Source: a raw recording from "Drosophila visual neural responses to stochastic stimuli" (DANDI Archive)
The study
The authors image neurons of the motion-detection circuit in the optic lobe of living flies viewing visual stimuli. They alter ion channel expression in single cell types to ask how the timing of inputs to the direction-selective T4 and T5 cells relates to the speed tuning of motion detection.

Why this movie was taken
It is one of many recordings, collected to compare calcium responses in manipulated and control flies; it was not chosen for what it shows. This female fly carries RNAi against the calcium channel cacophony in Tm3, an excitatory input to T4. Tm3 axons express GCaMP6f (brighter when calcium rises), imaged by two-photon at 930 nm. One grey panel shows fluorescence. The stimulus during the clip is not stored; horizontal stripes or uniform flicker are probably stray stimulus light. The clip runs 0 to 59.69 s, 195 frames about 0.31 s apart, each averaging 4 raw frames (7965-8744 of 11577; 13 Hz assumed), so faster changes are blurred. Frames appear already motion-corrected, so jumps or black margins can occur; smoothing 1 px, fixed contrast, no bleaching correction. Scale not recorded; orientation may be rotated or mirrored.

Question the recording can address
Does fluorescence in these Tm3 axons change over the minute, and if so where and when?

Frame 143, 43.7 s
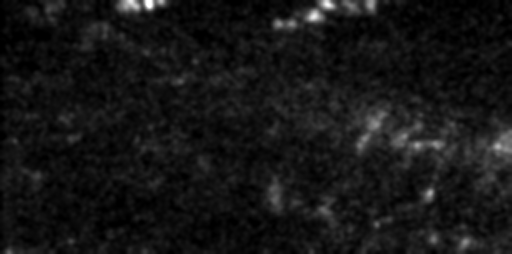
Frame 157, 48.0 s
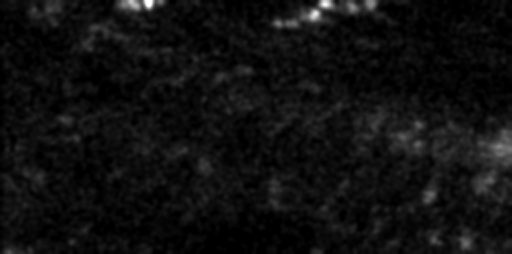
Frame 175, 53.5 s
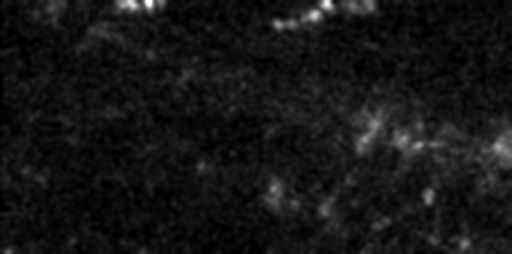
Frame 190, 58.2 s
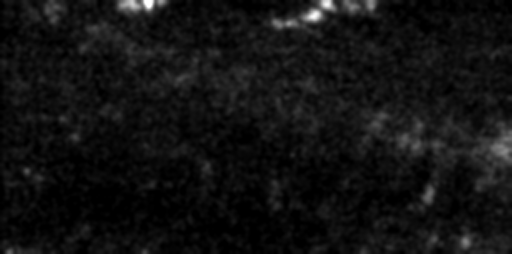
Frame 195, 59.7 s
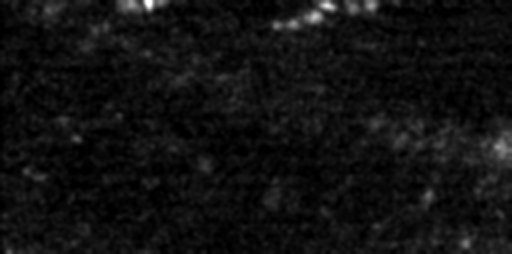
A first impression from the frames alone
Tm3 sites in one field appear to form a phasic-to-tonic series: clump and deeper row fade early, the band declines slowly, the deeper varicosity lasts longest. Seen: at 53.5 s the clump, deeper row, band and deeper varicosity are all bright. By 57.8-58.2 s the clump and deeper row are near rest, the band is partly raised and the deeper varicosity is still compact and bright. A similar ordering appears at 6.8, 16.9, 27.1 and 45.8 s, when the clump is weak and the band and varicosity persist. Known: GCaMP6f decay takes a few hundred milliseconds, so differences of seconds need continued entry, slow local clearance or buffering. Inference: arbors of Tm3 in different layers or columns may adapt differently, or have different channel complements after partial cacophony knockdown. A phasic site and a tonic site would give T4 different timing. The notes treat the slow varicosity separately and do not describe a graded series across sites.

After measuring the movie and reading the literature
Fast and slow calcium spots, not a graded series
In one fly's Tm3 (motion-pathway) neurons, some calcium spots follow six repeated bursts of activity quickly while a few others rise and fall about a second more slowly; the cause is untested.

The proposed four-step phasic-to-tonic series is not supported, and the experiments that would identify a cause (marker, stimulus record, sparse labels, clearance) cannot be run here. What remains is a fast/slow difference in one fly.

Tm3 fluorescence rises in six bursts about 10 s apart. The same period is the strongest rhythm in four of five other movies, so a repeated stimulus is likely but not stored. The clump's late response is about half its early one (0.47), while the deeper varicosity's is not reduced (1.11); the varicosity is later-weighted than the clump in 6 of 6 bursts. But the row, clump and band overlap: row2 is later-weighted than the left band in 5 of 6 bursts. The frames at 16.9 and 27.1 s do not show the order, and at 45.8 s the row is not below the band. The top row is later-weighted than the varicosity in 5 of 6 bursts.

Slow sites also start slowly. Relative onset is lower than at fast sites in 5-6 of 6 bursts at four of five slow sites. At those four, a smoothed copy of fast-site activity predicts held-out bursts better than an unfiltered copy or added step in 6 of 6 and a saturating curve in 5-6 of 6; smoothing backwards in time gives no gain. This favours slow local calcium handling. It does not prove it: after-burst persistence is consistent only at the varicosity and top row (6/6), and 3-4 of 6 elsewhere. An adapting model run from slow to fast sites also gains, though it explains less (0.68 versus 0.82). The top row fits a smoothed step better and may be another compartment or input. The varicosity's time constant depends on the fit, 0.4 or 0.7 s.

Averaging four frames cannot create second-long differences between sites. Out-of-focus mixing could create intermediate values, and a six-burst excerpt may not represent the session. The varicosity's response grows through the clip, flattering the 53-58 s example.

No other movie shows the same series. A second knockdown fly has reliable but narrower differences (rho 0.90); controls are weakly reliable (0.34-0.43) and noisier. Nothing can be attributed to cacophony.

The source paper could not be opened. The nearest opened paper shows bouton-dependent GCaMP kinetics set by excitability and clearance at the fly neuromuscular junction. What is new is only the observation in a Tm3 field; delayed delivery to T4 is untested.

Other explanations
1) Real adaptation/drive differences between columns or cells (the reader's idea): about 25%. For: the reverse adapting model gains (0.50 to 0.68); stimulus unknown; sites are spatially separate. Against: lower onset at slow sites in 5-6 of 6 bursts.
2) Other compartment (neurite, soma) or off-target cell type: about 20%, and likeliest for the top row. Against a fibre rule: other5 tract gains only 0.00-0.05 R2, other2 stalks have tau 0 in 3/3.
3) Static indicator saturation as sole cause: under 5% for the 4 sites (beaten in 5-6 of 6 bursts); cannot be dismissed for the top row (static 0.58 vs low-pass 0.62, and 0.66 combined).
4) Drift, focus, bleaching or stray light as sole cause: under 5%, but z-motion is not measurable and the varicosity's response rises 317 to 452 while the clump's moves 188 to 170, so the 53-58 s example is flattering.
5) Uneven cacophony knockdown: not testable.
Raw-data handling: averaging 4 frames (0.31 s) and 1-px smoothing apply equally everywhere and could not give a one-second difference between sites, but hide faster ones. A single plane mixes out-of-focus neuropil, which may produce the band's intermediate values. The clip is 780 of 11577 raw frames; six bursts of one stretch may not represent the session.

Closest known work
Nearest: PMC5818553 (opened). Fly neuromuscular boutons of tonic, phasic and modulatory types, imaged together, have different GCaMP time courses set by excitability and clearance; GCaMP mainly reflects residual calcium; half-decay about 0.5-0.8 s. Left as new: similar-scale differences among sites in one Tm3 field under visual drive, without a cause.
PMC10616905 (opened): boutons on one mushroom-body axon differ in learning-related calcium change; not kinetics.
PMC6581506 (opened): axon-terminal calcium stays sustained though firing adapts; not between sites.
PMC8371135 (opened): sustained Tm9 versus transient Tm4; between cell types.
PMC7655108 (opened): subcellular channel/receptor distribution in T4/T5; no Tm3 kinetics.
PMC4948842 (abstract only): mitochondria-dependent clearance differs between cortical boutons.

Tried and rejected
Four-step order. Static curve, fast+step, time-reversed and symmetric smoothing for varicosity, spotA, spotB and edge. Low-pass as the account of the top row: not established. Brighter-is-slower as a general rule: rejected. Fibres-are-slower rule: not supported. Lateral drift. Pure adaptation difference: not rejected.

